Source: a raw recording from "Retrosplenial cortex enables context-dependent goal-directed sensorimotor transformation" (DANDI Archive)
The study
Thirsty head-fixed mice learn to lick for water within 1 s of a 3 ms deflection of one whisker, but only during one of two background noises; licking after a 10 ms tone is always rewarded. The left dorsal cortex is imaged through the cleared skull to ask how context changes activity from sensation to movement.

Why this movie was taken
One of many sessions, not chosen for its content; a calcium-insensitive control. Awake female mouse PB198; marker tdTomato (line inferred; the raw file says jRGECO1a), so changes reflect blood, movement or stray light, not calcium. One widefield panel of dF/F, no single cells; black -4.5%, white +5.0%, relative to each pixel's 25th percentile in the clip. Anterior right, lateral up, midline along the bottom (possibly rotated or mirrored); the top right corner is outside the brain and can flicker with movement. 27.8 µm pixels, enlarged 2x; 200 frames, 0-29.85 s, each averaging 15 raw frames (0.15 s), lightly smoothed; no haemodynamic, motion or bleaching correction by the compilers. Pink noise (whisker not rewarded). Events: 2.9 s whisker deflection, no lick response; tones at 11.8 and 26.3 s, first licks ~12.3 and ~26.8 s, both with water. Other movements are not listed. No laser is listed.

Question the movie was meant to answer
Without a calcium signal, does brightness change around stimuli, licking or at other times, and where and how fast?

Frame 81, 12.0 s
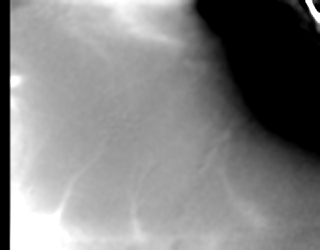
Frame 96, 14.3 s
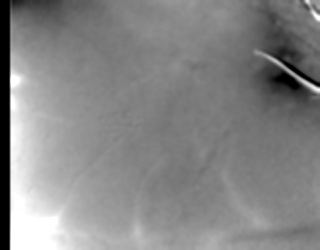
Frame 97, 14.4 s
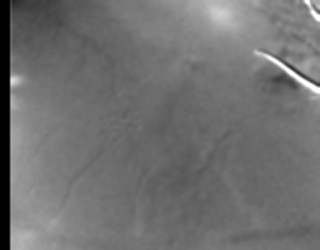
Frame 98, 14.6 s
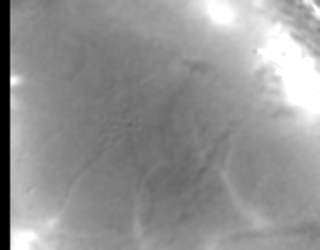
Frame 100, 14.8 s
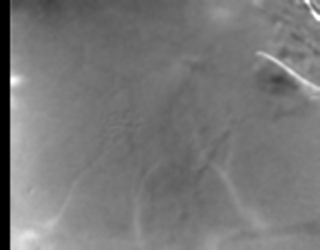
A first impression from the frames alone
Vein paling appears to have two phases: a sudden one at movement onset and a delayed one about 4 s after the tone. Seen: veins turn pale at 12.0 s, almost vanish at 13.5 s while the face shading continues, return by 14.8 s, peak near 16.2 s together with a narrow bright midline band, and fade by 18.9 s. In the second drink they are pale at 26.4-27.2 s, dark or faint at 28.5-28.9 s, and the middle and anterior branches are pale again at 29.9 s, about 3.6 s after the tone. Inference: the early phase is too quick for neurovascular coupling and suits displacement, defocus or venous pressure. The delayed phase has a time scale compatible with venous oxygenation rising after hyperaemia, and its slow fade outlasts the relief-like texture. The abrupt step at 16.1 s shows that movement still contributes, and the clip ends before the second delayed phase can be followed.

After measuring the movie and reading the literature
Veins pale twice after one tone-triggered drink
In a mouse carrying a calcium-blind fluorescent protein, three brain-surface veins turned pale when it moved to drink and again a few seconds later; the first paling is mixed with image movement, and the last part of the second looks more like a change in blood, though its cause was not tested.

Blood changes widefield brightness even when the fluorescent protein ignores calcium, so this control shows vessels. Three veins draining to the midline pale at 12.0 s, just after the tone and before the first detected lick, nearly vanish at 13.5 s, and pale again from about 14.5 s to 19 s. That complete two-phase sequence is seen in 1 of 2 drinks. In the second, the veins pale early, go dark, and only two of three are rising when the clip ends.

The tests that would settle the cause could not be run: no raw fluorescence, second wavelength, measured shift or trial average is available. One that could be run went against a simple story. Facial movement predicted vein paling beyond chance in only 1 of 4 movies. In another mouse, 1 of 2 tones gave delayed paling and the other gave darkening; in the same mouse's laser movie, 0 of 3 whisker-lick trials gave the early paling. A response at a fixed delay after the tone is therefore not supported, and neither is a general movement trigger.

The early phase is contaminated. Profiles of two veins are one-sided, relief texture is strong and 4-7% of pixels are clipped. Displacement continues, reversed, to about 16.5 s, and most of the 16.1 s step fits a brightening of the whole field. The cleanest part is the 17-18.6 s tail: profiles become symmetric, nothing is clipped, and corrected paling (+0.24%) exceeds every quiet window in the clip, while arteries are slightly darker than in any quiet window. However, a regression on relief that includes all frames absorbs most of this tail.

In one tone-free episode of the same mouse, displacement is followed by arterial darkening and then vein paling, the order expected from dilation and then better-oxygenated outflow. The arterial pattern resembles the tail (r 0.47-0.76). But veins and arteries change in opposite directions clearly in only 2 of 4 movies and together in another. I judge a blood contribution to the tail likely (0.7). Oxygenation is inferred and untested.

The nearest paper opened, PMC11931294, describes an early draining-vein decrease and a later increase around locomotion. PMC12119086 attributes changes in calcium-insensitive GFP to blood occlusion. What is left as new is small: the look of such signals in red fluorescence after one drink. The source text, as searched, does not discuss it.

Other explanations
1. Displacement or defocus. For: one-sided profiles and relief through 12-16.5 s; a regression on relief and shading fitted to all frames absorbs the 14.4-15.8 s plateau (residual about -0.05) and most of the tail (residual 0.07, anterior -0.01). Against: frames with similar relief in the two drinks have different vein contrast, although tissue brightness also differs; tail symmetric. Main part of the early phase 0.6; tail 0.15.
2. Added stray light or posture step. For: tissue rises 0.3 to 1.2 with the 15.9-16.2 s step, predicting about 0.13 of the 0.17 vein step. Against: tail survives the correction (+0.24), and arteries go the other way. Tail 0.1.
3. Venous volume or pressure change without oxygenation. For: early venous decreases are published; dark veins with tissue at -1.7% at 28.8 s fit a volume rise. Against: nothing decisive, one wavelength. 0.3 as the main cause of the tail.
4. Tone- or water-specific response. Against: paling without either, and failure at one PB195 tone. 0.05.
5. Spontaneous vascular fluctuation that happened to follow the drink. For: veins rise without recorded events in rec_16214273 and rec_16214361, and the facial-movement link is null in 3 of 4 movies. Against: main clip's largest rises follow its two tones. 0.2; overlaps the blood reading.
6. Neural calcium: excluded if the marker is tdTomato as inferred.

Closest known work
Nearest: PMC11931294 (opened). In 2343 spontaneous locomotion events, optical spectroscopy in awake mice shows draining veins of the sagittal sinus with an early fall in total haemoglobin, then an increase peaking at about 3.2 s. Same: midline draining veins, early then later change. Differs: locomotion, direct spectroscopy and large n; its later increase in volume would by itself darken veins, whereas these pale. Left as new: only the appearance in red calcium-insensitive fluorescence after a drink, in 1 complete trial.
PMC12119086 (opened, a check, excerpts): GFP brightness changes of about 1% at locomotion onset, attributed to haemodynamic occlusion, with widefield comparison. Differs: green; no drink-locked draining-vein sequence in passages read.
PMC6181368 (opened, a check, excerpts): expects relatively little haemodynamic artefact for red widefield imaging.
PMC8802326 (not opened, search text): body and face movements drive haemodynamic signals.

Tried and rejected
- My first reading, that the delayed paling follows movement in general, was withdrawn: the facial-movement correlation is null in 3 of 4 movies. The face index is crude and clipped, so this is not proof of no link.
- Relief regression: trained outside 14.3-19 s it leaves large residuals (+0.2 to +0.5), trained on all frames it removes the 14.4-15.8 s plateau and most of the tail. Not decisive.
- Venous-region map match: nearly unavoidable for any vein change; downgraded.
- rec_16214259 at 2.9 s: veins already very pale; uninterpretable.
- rec_16214374: first script returned nothing; rerun gives no clear paling, with an unregistered mask.
- Could processing create it? The 25th-percentile subtraction only shifts each pixel by a constant, and 0.15 s averaging cannot make a 2-4 s tail; dF/F without registration does turn displacement into bright and dark edges, and clipping and 8-bit conversion affect the early phase. The excerpt cuts off the second delayed phase.
- Artery and vein labels rest on branching and drainage only.

